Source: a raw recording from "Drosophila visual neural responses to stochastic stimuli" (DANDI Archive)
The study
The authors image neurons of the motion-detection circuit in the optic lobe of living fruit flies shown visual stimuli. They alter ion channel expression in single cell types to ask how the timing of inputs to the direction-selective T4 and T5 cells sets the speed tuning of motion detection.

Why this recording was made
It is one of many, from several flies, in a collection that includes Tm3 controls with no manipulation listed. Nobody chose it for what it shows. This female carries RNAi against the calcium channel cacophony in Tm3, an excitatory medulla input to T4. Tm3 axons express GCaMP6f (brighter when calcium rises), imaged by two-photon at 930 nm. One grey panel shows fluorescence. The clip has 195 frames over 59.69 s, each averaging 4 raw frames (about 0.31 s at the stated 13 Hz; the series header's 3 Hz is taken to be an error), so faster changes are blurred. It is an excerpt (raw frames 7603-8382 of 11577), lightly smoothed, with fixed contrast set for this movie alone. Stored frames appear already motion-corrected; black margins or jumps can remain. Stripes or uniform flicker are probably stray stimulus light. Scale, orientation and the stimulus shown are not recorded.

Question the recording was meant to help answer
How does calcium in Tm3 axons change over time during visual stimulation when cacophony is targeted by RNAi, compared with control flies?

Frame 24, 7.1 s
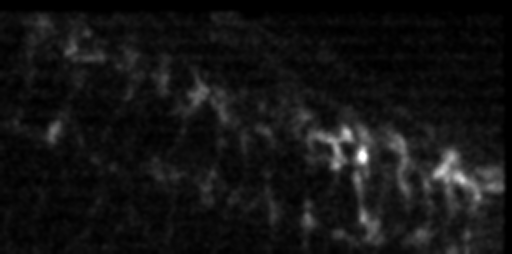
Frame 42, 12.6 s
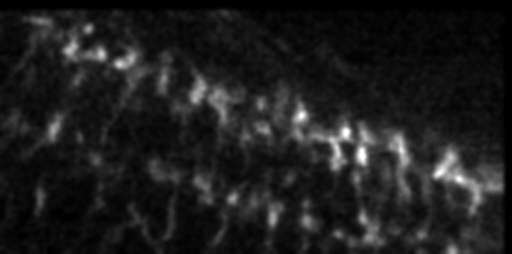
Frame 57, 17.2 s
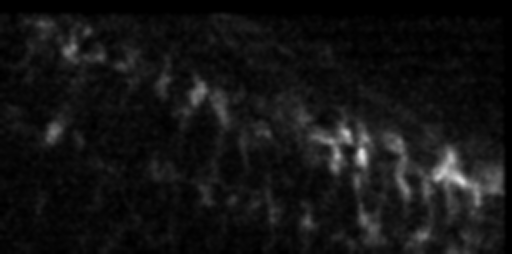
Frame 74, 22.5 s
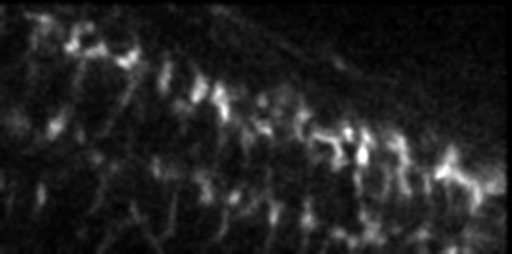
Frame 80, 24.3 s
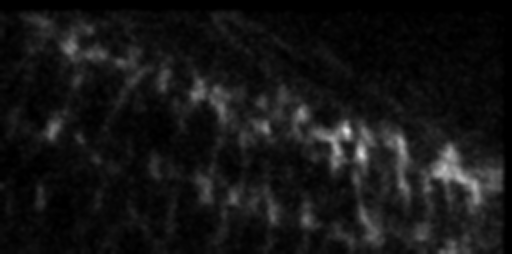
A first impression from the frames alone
Late fading may belong to whole Tm3 cells rather than single boutons. Seen: the persistent bouton is not alone in outlasting its neighbours. The axon below it stays traceable and relatively bright during the same falls (7.1, 26.8, 37.2, 47.4 s). At the other end of the band, the oval varicosity also stands out above its faded neighbours at 7.1, 16.9-17.2, 26.8-28.9, 37.2-37.5, 47.4-47.7 and 56.9-57.8 s, and from 26.8 s it appears joined by a slanting axon to a late-fading band cluster. Inference: terminal, axon and second varicosity of a putative single cell decay together, so the difference may be set per cell. Candidates are uneven cacophony knockdown, different indicator level or calcium buffering, or a different receptive-field position. The notes treat the lag as a property of one bouton and of the fainter-end cluster separately. Uneven RNAi would give an internal comparison within one fly, but this movie cannot show it.

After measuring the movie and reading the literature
Late-fading Tm3 calcium groups along columns, cause unknown
In one fly, calcium that is slow to fade after each of six bouts of activity tends to line up along the direction of the nerve fibres, so neighbouring swellings on one fibre often fade alike, but whether this belongs to single cells, and why it happens, was not tested.

Tm3 neurons carry light-increment signals to T4. In this fly, with cacophony RNAi in Tm3, axonal calcium rises and falls in blocks about 10 s apart. The first reader proposed that parts which fade late belong to the same cells. What decides that, single-cell labelling, is missing, as are the stimulus record and any cacophony reporter. Cell identity and cause are therefore untested.

The pixels support the observation. The bouton, the axon below it and a second-row spot keep more signal than all ten mid-band sites on six of six falls; the oval on the opposite side does so on six of six, its lower axon and band cluster on five of six. Clipping does not explain it. Yet seven other sites toward the right end also do so on six of six falls, so the two units are not exceptional.

Do linked parts fade together? In 5 of 13 hand-linked pairs they agree better than 95% of unlinked pairs at the same distance; all five lie in the two units the reader picked (5 of 9), and none of four pairs on two other axons passes. A second spot below the bouton fades early. An anatomy-free test is stronger: on six of six falls, late fading is more alike along the axon direction than along the layer, also without the bouton's strip or the whole right end. Rows also match at zero shift. This supports grouping by column or patch. Tm3 are multicolumnar, so a strip need not be one cell.

The cause stays open. Stable differences between sites are the larger part of the variance, as a fixed cell or regional property would give. A bout-dependent part is also there: the left unit's lateness about doubles on falls 3 to 5, with a whole corner joining on fall 3. Shared local input or circuit activity fits both parts but is not proved; fast fluctuations shared across the field weaken a receptive-field account.

Could the processing make this? Four-frame averaging and smoothing blur time and link adjacent pixels, so neighbouring bouton and axon are weak evidence, but they act equally in all directions and do not reach 60-110 px. In-plane shift predicts too small a change. Axial motion remains possible. Only about 60 s of some 890 s was seen.

The column pattern is absent in two of two other RNAi movies, and the one usable control is near zero, so RNAi has no support as the cause. Tm9 heterogeneity is the nearest published case. The source paper could not be opened.

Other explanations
1. Fixed per-cell difference (knockdown, GCaMP level, buffering), about 25%. For: B on 6 of 6 falls, C's oval 6 of 6, dominant stable site effect, B's longer tau with similar decay start. Against: it alone does not give C's twofold change between falls; late sites form a regional group (7 of 7 right-hand sites named above); no brightness relation (rho .25, p .14, n=37; this does not test knockdown). Uneven RNAi specifically has no test.
2. Optics: right-hand haze, out-of-focus light and lateral spread, about 17%. Right third retains more on all six maps (rho with x .39, p .017). Local background subtraction leaves B at .52-.78 vs .16-.42 at I_200, q272 and q306, and the axon-wise pattern survives removal of the right end. Adjacent bouton-axon similarity may still be light spread.
3. Movement or focus change, about 10%. The image moves about 1-2.5 px at falls. On plateau frames the same shift predicts 0.93-1.13-fold changes, too small for the effect; only the oval showed a relation (rho .28, p .019, against raised retention). Axial motion cannot be measured.
4. Clipping or bleaching, about 3%: unclipped pixels and axon agree; the cycles reverse.

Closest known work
Nearest: PMC10882054 (opened): Tm9 calcium responses to full-field flashes vary between cells, linked to heterogeneous wiring, while the other Tm types compared are wired more uniformly. Same: variation within one medulla cell type. Differs: Tm9, no RNAi, no comparison along an axon. Left as new: only that Tm3 late fading lines up along columns in one movie.
PMC5435463 (opened): Tm3 are multicolumnar and cannot be assigned to one column, so a strip need not be one cell.
PMC6823504 (opened): per-site Mi1 filters at about 13 Hz under full-field stochastic flicker; no Tm3 decay.
PMC13211874 (opened): blocking C2/C3 changes T4 flash responses; the decay difference was not significant (p .15).
PMC7655108, PMC13643278 (opened): channel localisation, cacophony as presynaptic calcium channel; passages read do not treat uneven knockdown.

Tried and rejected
Corrected after a check: unit C is not absent on falls 1, 2 and 6, only smaller; the layer-direction value quoted before (about .2) used image horizontal, whereas the tilted layer gives .31; the far pairs were not all at .11-.14. Half-decay times were too coarse at 0.31 s per frame. Whole-trace residual correlation mixed unrelated sites. Second-row spot B_2nd was picked by eye; the next spot below, B_2ndlow, fades early (.36), and B's axon matches an unlinked spot (q306, .55) better than B_2nd (.42) in fall-specific decay. Clipping, in-plane shift, brightness and haze alone did not suffice. Searches found no Tm3 cell-by-cell decay report.

